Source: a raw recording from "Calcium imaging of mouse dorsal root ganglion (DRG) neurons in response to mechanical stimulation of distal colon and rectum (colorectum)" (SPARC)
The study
The authors remove colorectum, spinal nerves and DRGs still connected, keep them in warm Krebs solution, and record whole ganglia during mechanical stimulation (distension, mucosal shear) and then chemical stimulation of the colorectum, to find which neurons respond and where they lie.

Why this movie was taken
It is one of many recordings across ganglia and stimuli, not chosen for what it shows. It is the T13 ganglion of a male mouse, 22.8 weeks, zymosan group. The stimulus, read from the file name, is probably graded distension (steps from 15 to 60 mmHg); onset times are not recorded. VGLUT2 sensory neurons express GCaMP6f (brighter when calcium rises); only a small share of a ganglion's neurons serve the colon. Widefield; 175 frames over about 34 s (timed from this mouse's other recordings), one in 16 of 2800 kept, so brief events can be missed. Scale not recorded. Top: fluorescence, reduced in size. Bottom: same field, aligned, each spot's rise over baseline relative to its surroundings (black none, white 4%), lightly smoothed; it hides field-wide changes, and focus shifts, movement or debris can light it up. Rings or crescents there are probably dust.

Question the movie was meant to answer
Do any neurons in this ganglion change their calcium signal during the recording, and if so, which, where and when?

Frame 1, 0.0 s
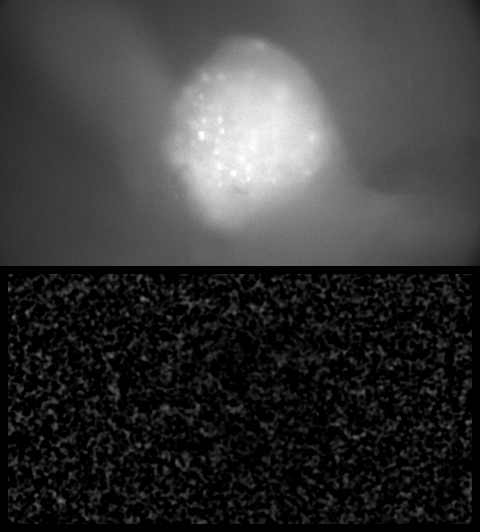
The T13 ganglion holds the cell bodies of sensory neurons, each sending one axon branch to the periphery and another toward the spinal cord. A small subset supplies the colorectum, at this level probably by the splanchnic route. In such afferents, stretch of the gut wall opens mechanosensitive channels at the endings; if the depolarisation reaches threshold, spikes travel up the axon and can invade the soma, where voltage-gated channels admit calcium and GCaMP6f brightens. Probable graded distension therefore asks which somata are driven by colorectal stretch, and at what pressure. Intracolonic zymosan is used elsewhere to make mice hypersensitive to distension, in a model described as non-inflammatory (PMC3477568), and it leaves fewer afferents mechanically silent (PMC6288476). Lower thresholds are therefore possible, though one ganglion without a control cannot show that.

At the start the ganglion appears quiet. Several dozen somata stand out, mostly along one flank, against a diffuse glow that probably comes from deeper, out-of-focus neurons. Their brightness is not evidence of firing: it could reflect strong GCaMP6f expression, high resting calcium or simply lying in focus. The rise-over-baseline map shows only fine grain across ganglion and surroundings alike, with no soma-sized spot, so no neuron is detectably above its baseline yet.

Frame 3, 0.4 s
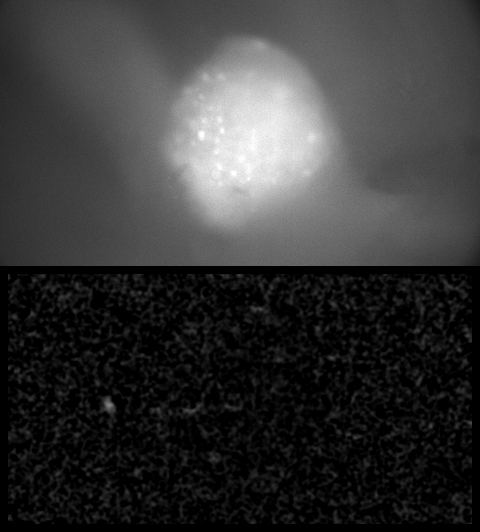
The ganglion's sensory neurons still show no convincing calcium rise, so no colorectal afferent can be called active in these first 0.4 s. The one compact spot that brightens above baseline lies well outside the ganglion, beyond the flank where most of the resolved somata sit. DRG cell bodies are packed inside the ganglion, so this is unlikely to be a responding neuron. The spot also begins as a faint, spread-out patch and tightens while moving about two soma widths, which fits a particle drifting in the bath and not calcium entering a fixed soma.

Within the ganglion, faint arcs lie near the brightest somata on that flank, but they do not fill a cell body as a GCaMP6f transient should; dust or slight tissue movement is more likely. Either the stimulus has not begun, or the pressure is still below the threshold of any gut afferents in view; without onset times, the two cannot be separated.

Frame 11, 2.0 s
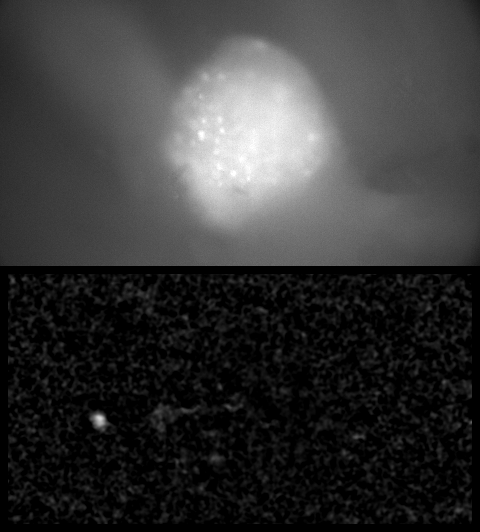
No neuron in the ganglion gives a clear calcium transient by 2.0 s, so any colorectal afferents here are still silent or firing too little to raise somatic calcium detectably. The brightest signal keeps travelling, shifting by more than a soma's width while its shape changes. A fixed cell body cannot do that, so this strengthens the reading of a particle drifting in the bath.

Within the ganglion, one weak candidate is a faint, roughly soma-sized spot near the resolved neurons toward the tapering end. It stays in place and is slightly clearer than at 0.4 s, but only just exceeds the background grain. A small, sustained calcium rise in a neuron below the focal plane would look like this.

A broader patch grows at the ganglion's margin beside the arcs. The ganglion itself holds still over these two seconds, to well within a tenth of a soma's width, so new movement does not explain the patch. It could be a weakly active or out-of-focus cell at the edge, or debris near the drifting particle, and its diffuse outline cannot separate these. The arcs are steady and outline no cell body, as expected of dust seen from a fixed offset.

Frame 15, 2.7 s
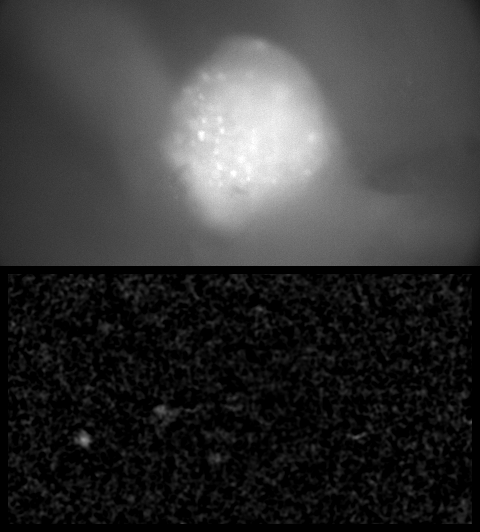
No neuron switches on clearly between 2.0 and 2.7 s, so colorectal drive to this ganglion, if it has begun, is still not visible in its somata. The weak candidate toward the tapering end stays in place but neither climbs nor decays, and ends slightly fainter. A fresh burst of spikes would be expected to build somatic calcium over several hundred milliseconds, so this flat signal argues against a new response, though a low, steady firing rate cannot be excluded.

The patch at the ganglion's margin tightens from a diffuse smear into a nearly soma-sized spot. A neuron at the edge could do this as its calcium rises, and the ganglion is not moving measurably while it happens. However, the peak wanders slightly as it condenses, and no distinct soma appears there in the fluorescence, so an out-of-focus cell or loose debris at the edge are both possible. The particle outside keeps drifting away from the ganglion and dims.

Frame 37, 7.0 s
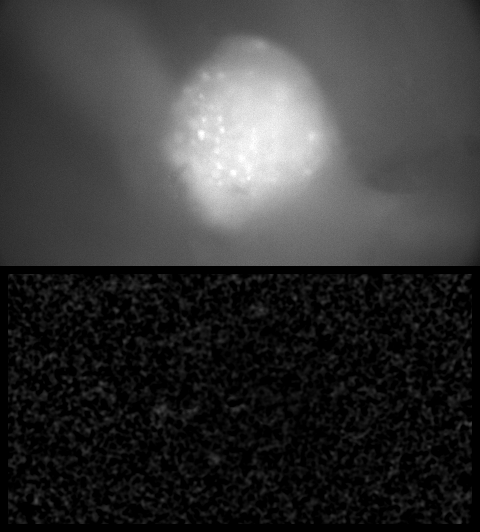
The ganglion makes its first measurable movement of the recording while its neurons stay free of any clear calcium transient. From about 5.7 s the tissue shifts slowly by about a tenth of a soma's width, and the shift is still held at 7.0 s. A second distension recording of this ganglion begins to move at the same moment, whereas the mucosal shear recordings move differently, so the distending colon pulling on its nerves is a likely cause. If so, a first, low pressure step has probably begun and no afferent in view answers it strongly.

The margin patch stays near its brightest until 5.9 s, then weakens as the arcs beside it fade and the tissue shifts. That coincidence favours displacement, though a weak response at the edge is not excluded. The candidate toward the tapering end dips near 3.1 to 3.5 s and returns in the same place, staying faintly lit without a strong rise.

The spot outside the ganglion moves a little further away and is gone by 4.1 s, as expected of a drifting particle. There is also no sign of strong ongoing firing, which sensitising treatments can induce in other preparations, but isolated spikes could escape detection.

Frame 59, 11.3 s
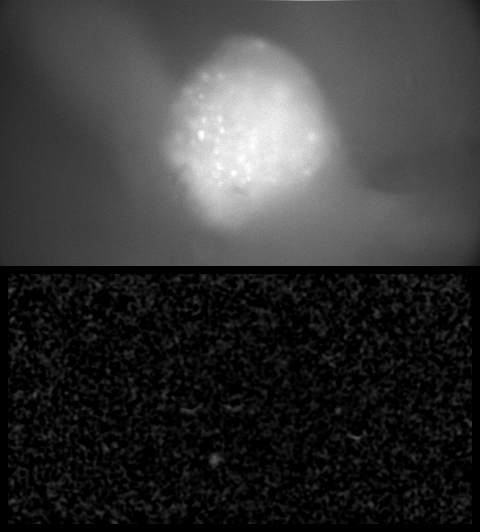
One fixed spot near the tapering end of the ganglion is probably a weakly active neuron lying below this focal plane. It stays about 0.5 to 1% above its surroundings, is clearer at 8.2 to 8.6 s, sinks near 9.8 s, then returns in the same place and is clearest at 11.3 s. A neuron firing a few spikes at a time could do this, with calcium entering in small amounts and being cleared between them. Its outline is broad, and a sharper soma within about a quarter of a cell width of it gives a strong transient in a shear recording of this ganglion at another depth.

The ganglion's small displacement ends at about 10.2 s, four to five seconds after it began, about the length of one pressure step in related work (PMC6513768). The arcs along the flank then return to their earlier look, and a new one shows on the opposite side. The spot does not follow this: it is bright at 8.6 s while the tissue is displaced and again after release. Movement therefore explains the arcs better than the spot. The margin patch flickers up near 7.4 s, fades by 10.0 s, and does not return with the arcs, so its source stays open. No other neuron responds.

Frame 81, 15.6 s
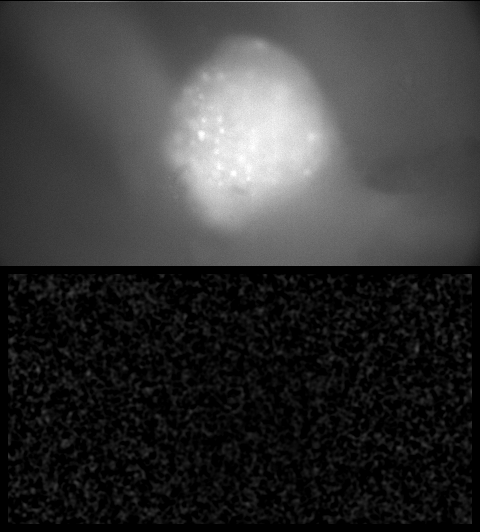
The candidate neuron near the tapering end reaches its clearest signal at about 12 s, then returns slowly to the level of its surroundings, and the ganglion is quiet by 15.6 s. The spot weakens by 12.9 s, is faint at 13.5 to 14.1 s and is gone by about 15 s, without shifting position. A decline spread over about three seconds is slower than GCaMP6f needs to follow one burst ending, so the neuron probably tapered off its firing, with calcium pumped out or buffered as entry fell.

The ganglion also shifts again, slightly, from about 11.8 s and stays shifted to the end of this interval, which is when the arcs fade. The spot does not track that step: it peaks after the shift has begun and declines while the tissue is held. A separate, cellular source is therefore favoured over displacement, although a slow drift in depth could still add to the decline.

The new shift is probably a second, modest pressure step. If so, the candidate loses its signal during stretch and no other neuron brightens, so this level does not visibly recruit afferents here.

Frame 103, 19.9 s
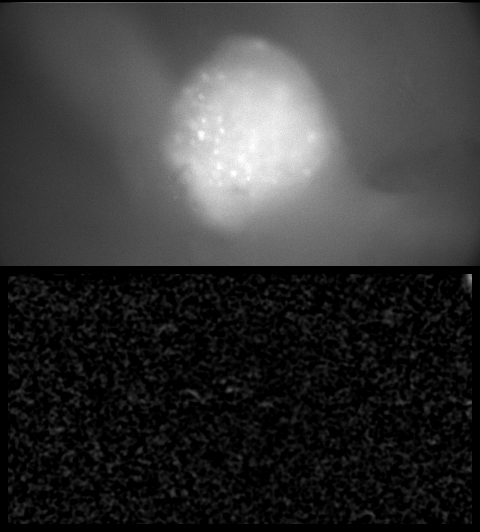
Two faint, soma-sized spots brighten between about 16.4 and 18.4 s, one deep in the body of the ganglion and one toward the flank opposite the resolved somata. They rise by only about 1% but hold their places for more than a second, and the deeper one stands well clear of the local noise. They rise as the earlier small shift is released, at about 16.7 s, and the tissue then stays still until 18.3 s. A few spikes in out-of-focus neurons could do this; a small change of depth at the release is the main alternative. The deep spot is lost by 18.8 s, while the other fades more gradually. The candidate near the tapering end stays at baseline.

From about 18.4 s the ganglion shifts again, by about a quarter of a soma's width, more than before. A thin arc and a small spot appear beside the brightest somata without filling them, and the field's corner, far from any DRG neuron, brightens too. Another recording of this ganglion under probable distension starts to move at the same time, so this is probably a third, stronger pressure step. No soma switches on with it.

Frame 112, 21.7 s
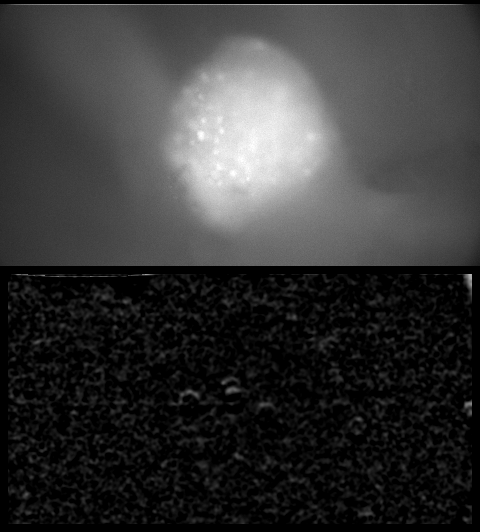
The ganglion's neurons stay quiet through 21.7 s: no soma fills with signal as calcium entry from a train of spikes would make it do. What grows is movement. The arc beside the brightest somata strengthens gradually over nearly two seconds, and the small spot near it resolves into stacked crescents, so it was not a responding cell. These crescents all curve the same way, and a faint ring appears outside the ganglion where no DRG soma should lie. Together with the strengthening field edge, this fits the tissue sliding further past fixed dust as the images are realigned, reaching about half a soma's width.

A distending colon tugging on the attached nerves is the likeliest cause. The second distension recording of this ganglion creeps in the same way over the same seconds, while neither shear recording does, so random bath flow or relaxation would be a poor match. The continuing creep would then reflect the gut wall or nerve yielding under steady pressure, which is a guess. A faint spot toward the tapering end at 21.5 to 21.7 s barely exceeds the grain and appears as the crescents strengthen, so it does not count as renewed firing.

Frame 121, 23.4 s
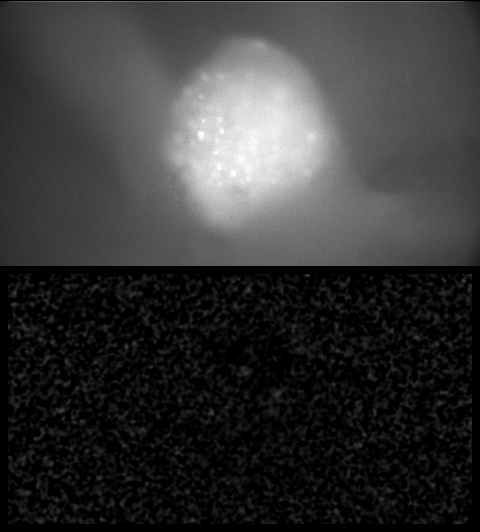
The ganglion's neurons remain without a clear calcium response through 23.4 s, and the loss of the crescents strengthens the movement reading. The crescents beside the brightest somata persist to 23.1 s, then vanish by 23.4 s together with the bright field edges. Calcium leaving separate somata would fade more gradually, usually over several hundred milliseconds with GCaMP6f, and could not switch off signals outside the ganglion at the same moment. The camera field's edge also shifts relative to the aligned ganglion, so the tissue has slipped back close to its earlier position.

The displacement began at about 18.4 s, so it lasted about five seconds, the length of a distension step in a related study (PMC6513768). Pressure was therefore probably released at about 23.3 s, having driven no soma that can be seen here.

A faint arc along the ganglion's margin from 22.3 to 23.1 s disappears in the same step, so it too was probably displacement. With these gone, the map shows low grain and a weak smudge deep in the ganglion, about 1% above its surroundings and still too new to call a neuron.

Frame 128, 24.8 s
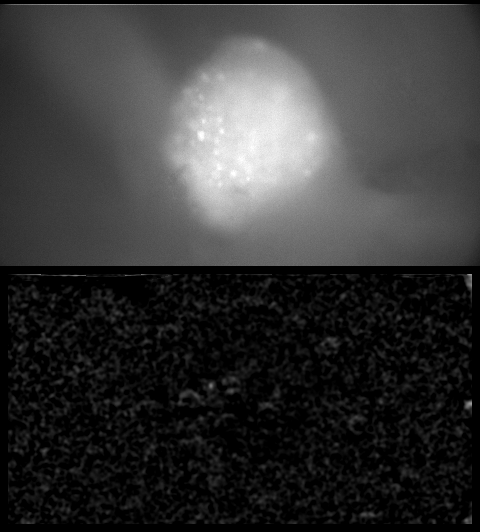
One neuron among the resolved somata gives a brief calcium transient, the most soma-like signal so far. It starts at 23.8 s, is near its peak by 24.0 to 24.2 s and holds to 24.8 s, and the fluorescence itself brightens there by about 2%. That onset suits a short burst of spikes, with calcium entering the soma faster than pumps and buffers remove it. The tissue is still from 23.5 to 24.6 s, so displacement cannot explain the rise. A neuron at the same place gives repeated, larger transients in a second distension recording of this ganglion, focused at another depth, which makes a real cell the best reading.

The deep smudge also behaves like a neuron, though a weaker and more blurred one. It rises at about 23.3 s and stays about 1% above its surroundings to 24.8 s, and a shear recording shows a clearer transient at nearly the same site.

Both cells brighten within about half a second of the tissue slipping back. That could reflect a shared off-response as the colon empties, or spontaneous firing that happens to fall there. Around 24.7 s the ganglion starts to move again.

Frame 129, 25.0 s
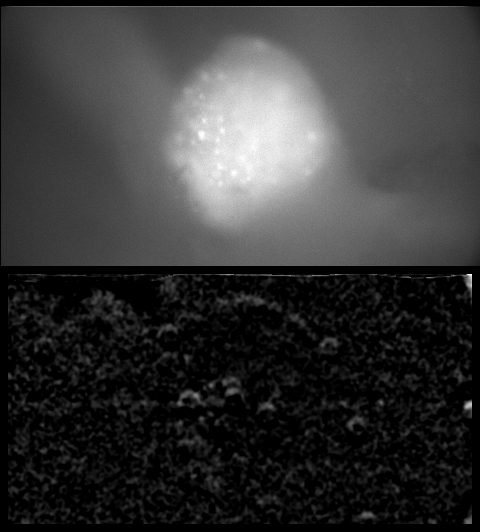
The neuron among the resolved somata is still above baseline at 25.0 s, having dimmed only slightly while the ganglion begins a large shift. Its fluorescence falls by no more than about a fifth in 0.2 s, a pace that calcium clearance and release from GCaMP6f can produce. In the rise map it looks weaker because neighbouring crescents intrude on a signal measured relative to its surroundings. A short burst that has ended or slowed therefore remains the best reading. The deep, blurred neuron is harder to follow at this moment for the same reason.

Movement is now the largest visible event. Crescents curving the same way strengthen inside and outside the ganglion, its blunt end gains a faint rim, and the camera field's edge shifts further against the aligned tissue. The displacement grows to most of a soma's width within about 0.4 s, the fastest and largest so far, so this is probably the start of a further, higher distension step. No other neuron switches on with it.

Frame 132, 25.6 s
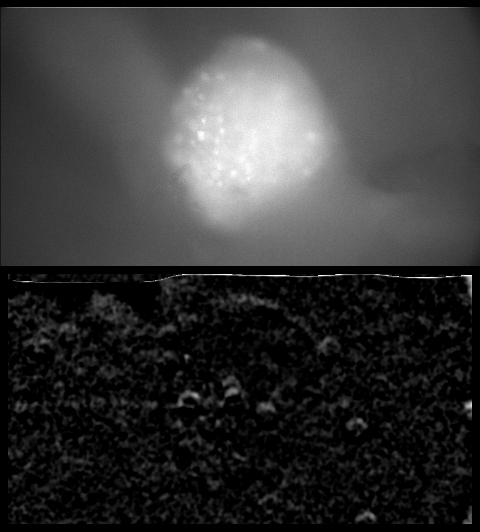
The neuron among the resolved somata continues to unload calcium through 25.6 s, while the tissue is held in a displaced position. Its fluorescence is still about 1% above its surroundings at 25.4 to 25.6 s, roughly half its peak, so the decline takes the better part of a second, as GCaMP6f normally does after a short burst. The rise map hides much of this between the crescents. The deeper, blurred neuron keeps its small signal, so movement has not abolished it.

The camera field's edge reaches its new position against the aligned ganglion by 25.2 s and then barely moves to 25.6 s, while the similarly curved crescents persist inside and outside the ganglion. The tissue is displaced by nearly one soma width. If a strong pressure step is now being held, neither of these neurons increases its firing with it and no new soma joins, which counts against either being a sustained stretch detector.

A tiny spot higher on the same flank becomes clearer by 25.4 s and stays in place. It is smaller than a typical soma here and lies close to a bright one, so a displaced cell edge is likelier than calcium entry.

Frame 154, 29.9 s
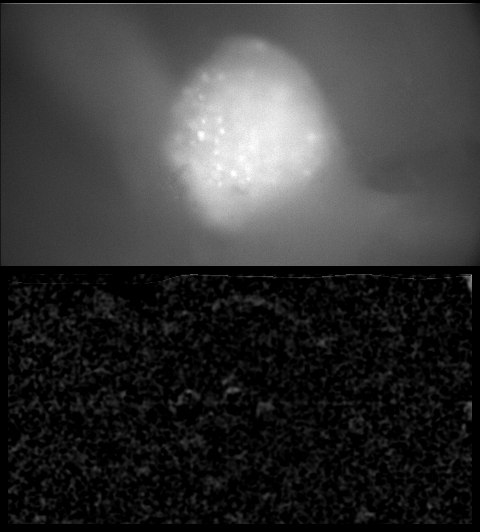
The two weakly active neurons fall silent during this interval, and the tissue, after about five seconds of displacement, moves most of the way back. The neuron among the resolved somata reaches baseline by about 26.2 s. The deeper one holds about 1% until 26.2 s and fades over the next second or so. Both decline while the ganglion is displaced, so neither is kept firing by what is probably the strongest distension step. The neuron among the resolved somata does not reappear as the tissue settles; a brief transient that has ended would leave exactly this.

The crescents inside and outside the ganglion keep their places and similar curvature to 29.1 s, then all weaken together by 29.9 s as the camera field's edge shifts back. Displacement began at about 24.7 s, crept slightly further, and ended abruptly at about 29.8 s. This is again the length of a five-second pressure step, and the largest shift so far. Faint remnants mean the return is incomplete.

An irregular patch near the bright somata comes up from 26.4 s, and the tiny spot higher on the flank flickers to 29.1 s; both are lost with the crescents, as displaced cell edges would be.

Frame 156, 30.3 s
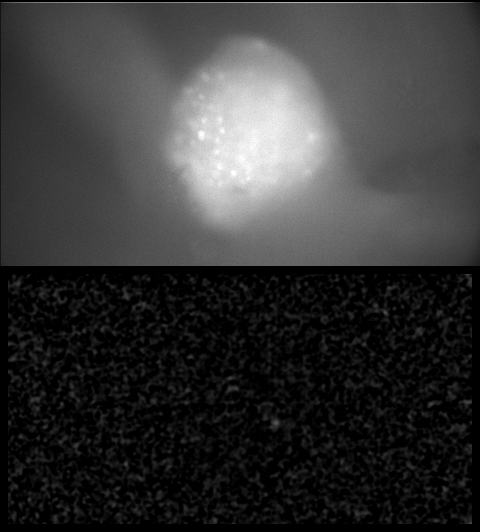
The ganglion nearly finishes settling, and one neuron deep in its body begins to brighten. By 30.1 s the displaced camera-field edge and the faint rim at the ganglion's blunt end are almost gone, and the remaining crescents thin to a trace by 30.3 s. A faint, soma-sized spot strengthens in the same place through 29.9, 30.1 and 30.3 s, and the local fluorescence rises to about 1% above its earlier level. GCaMP6f can rise within 0.2 s after a few spikes, so this may be the onset of firing. It is still small and no distinct soma has emerged there, so persistence in place would be the better test.

The timing matters. The spot appears just as the tissue returns, so if displacement marks distension, this neuron starts after release of the strongest step and was not firing visibly during it. A residual shift could add to such a small signal, but the larger displacement earlier gave no rise at this site. The neuron among the resolved somata is still absent, consistent with a transient that ended about four seconds ago.

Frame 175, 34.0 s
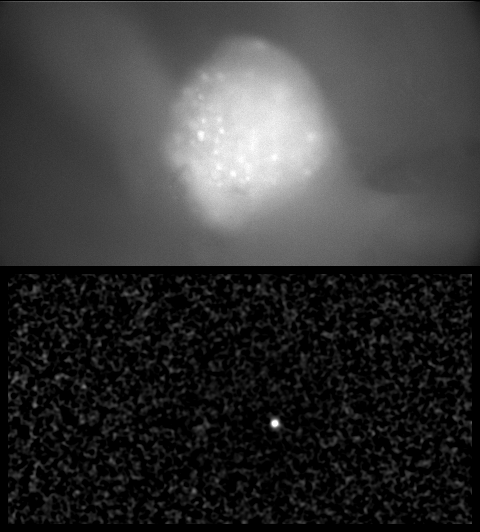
One neuron deep in the body of the ganglion gives the recording's strongest calcium response. Its signal climbs in the same place through 30.9 and 31.5 s, exceeds 3% above its surroundings by 32.0 s and is still rising at 34.0 s, when it reaches about 5% in the fluorescence and passes the map's 4% ceiling. A distinct soma, not resolved at 30.3 s, emerges there. No crescents or displaced field edges accompany most of this rise, and the resolved somata do not brighten, so movement is a poor explanation.

A climb lasting nearly four seconds suggests repeated spiking, with calcium entering the soma faster than it is cleared. It is slow, however: a related study counted spike transients as rises of 3% within 0.2 s (PMC6513768), so many small increments, a neuron partly out of focus or calcium release from stores could all contribute.

The rise begins within about 0.3 s of the tissue returning from its largest displacement and grows after it. If that displacement was the last distension step, the neuron was not recruited by crossing a threshold during stretch; an after-discharge, an off-response or spontaneous firing fit better. The recording ends with the signal still climbing, so its recovery is unseen.

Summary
Spinal sensory neurons have their cell bodies in the T13 ganglion. When spikes from the periphery invade a soma, calcium enters and GCaMP6f brightens, so a local, fixed, soma-sized rise reports firing. The whole ganglion also moves in four episodes, at about 5.7 to 10.2, 11.8 to 16.7, 18.4 to 23.3 and 24.7 to 29.8 s, from about a tenth of a soma's width in the first two to a full width in the last. A second distension recording of this ganglion moves at the same times and neither shear recording does, so these are probably the four distension steps, transmitted through the attached nerves. No neuron switches on strongly during any of them. A spot near the tapering end, faint from the start and clearest near 12 s, fades by about 15 s. Two faint spots appear at about 16.4 to 18.4 s. A neuron among the resolved somata gives a brief transient from 23.8 to about 26 s, alongside a weaker, deeper one from 23.3 to about 27 s. Finally, one neuron in the interior brightens from about 30.1 s, just after the last displacement ends, and is still climbing at 34.0 s. A bright spot outside the ganglion drifted away by 4.1 s and was debris.

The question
Yes. One neuron changes its calcium signal strongly: it lies in the ganglion's interior, apart from the main group of resolved somata and toward the opposite flank. It starts at about 30.1 s, passes 3% by 32.0 s and reaches about 5% at 34.0 s. A second, among the resolved somata, gives a small but clear transient of about 2% that peaks at 24.0 to 24.8 s and decays over about a second; a neuron at the same place is strongly active in the second distension recording. A deeper cell at 23.3 to 27 s and the one near the tapering end are probable, since each has a clearer counterpart in another recording of this ganglion. The two spots at 16.4 to 18.4 s are only possible. None follows the displacement steps as a stretch receptor should, and the movie cannot show whether any of them serves the colon.

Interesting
1. The strongest responder was indistinct at rest, while the brightest somata changed by less than 1%. Resting brightness may therefore reflect expression, resting calcium or focus and not responsiveness, and choosing cells by it would miss neurons like this. I am confident of the observation, not of its generality. Comparing resting and peak signals across ganglia, with colonic retrograde tracing, would test it.

2. The ganglion's own movement appears to record the stimulus. Its episodes last about five seconds, as distension steps do in related work (PMC6513768), recur at the same times in a repeat, and resemble those in distension recordings from two other mice. Confidence is fairly high for timing and low for pressure. Logged pressure alongside image displacement would test it and could recover missing onset times across the dataset.

3. The clearest calcium rises start within about half a second after a displacement ends, at 23.3 and 29.8 s. This could mean off-responses or after-discharge when the gut is released, or spontaneous firing, and weak signals are also easier to see when the tissue is still. Cells at or near some of these sites also fire during shear, and the neuron of 23.8 s fires at other phases in the repeat, so spontaneous activity is at least as likely; confidence is low. Repeated steps, a long recording without stimulation and cutting the colonic nerve would separate these.

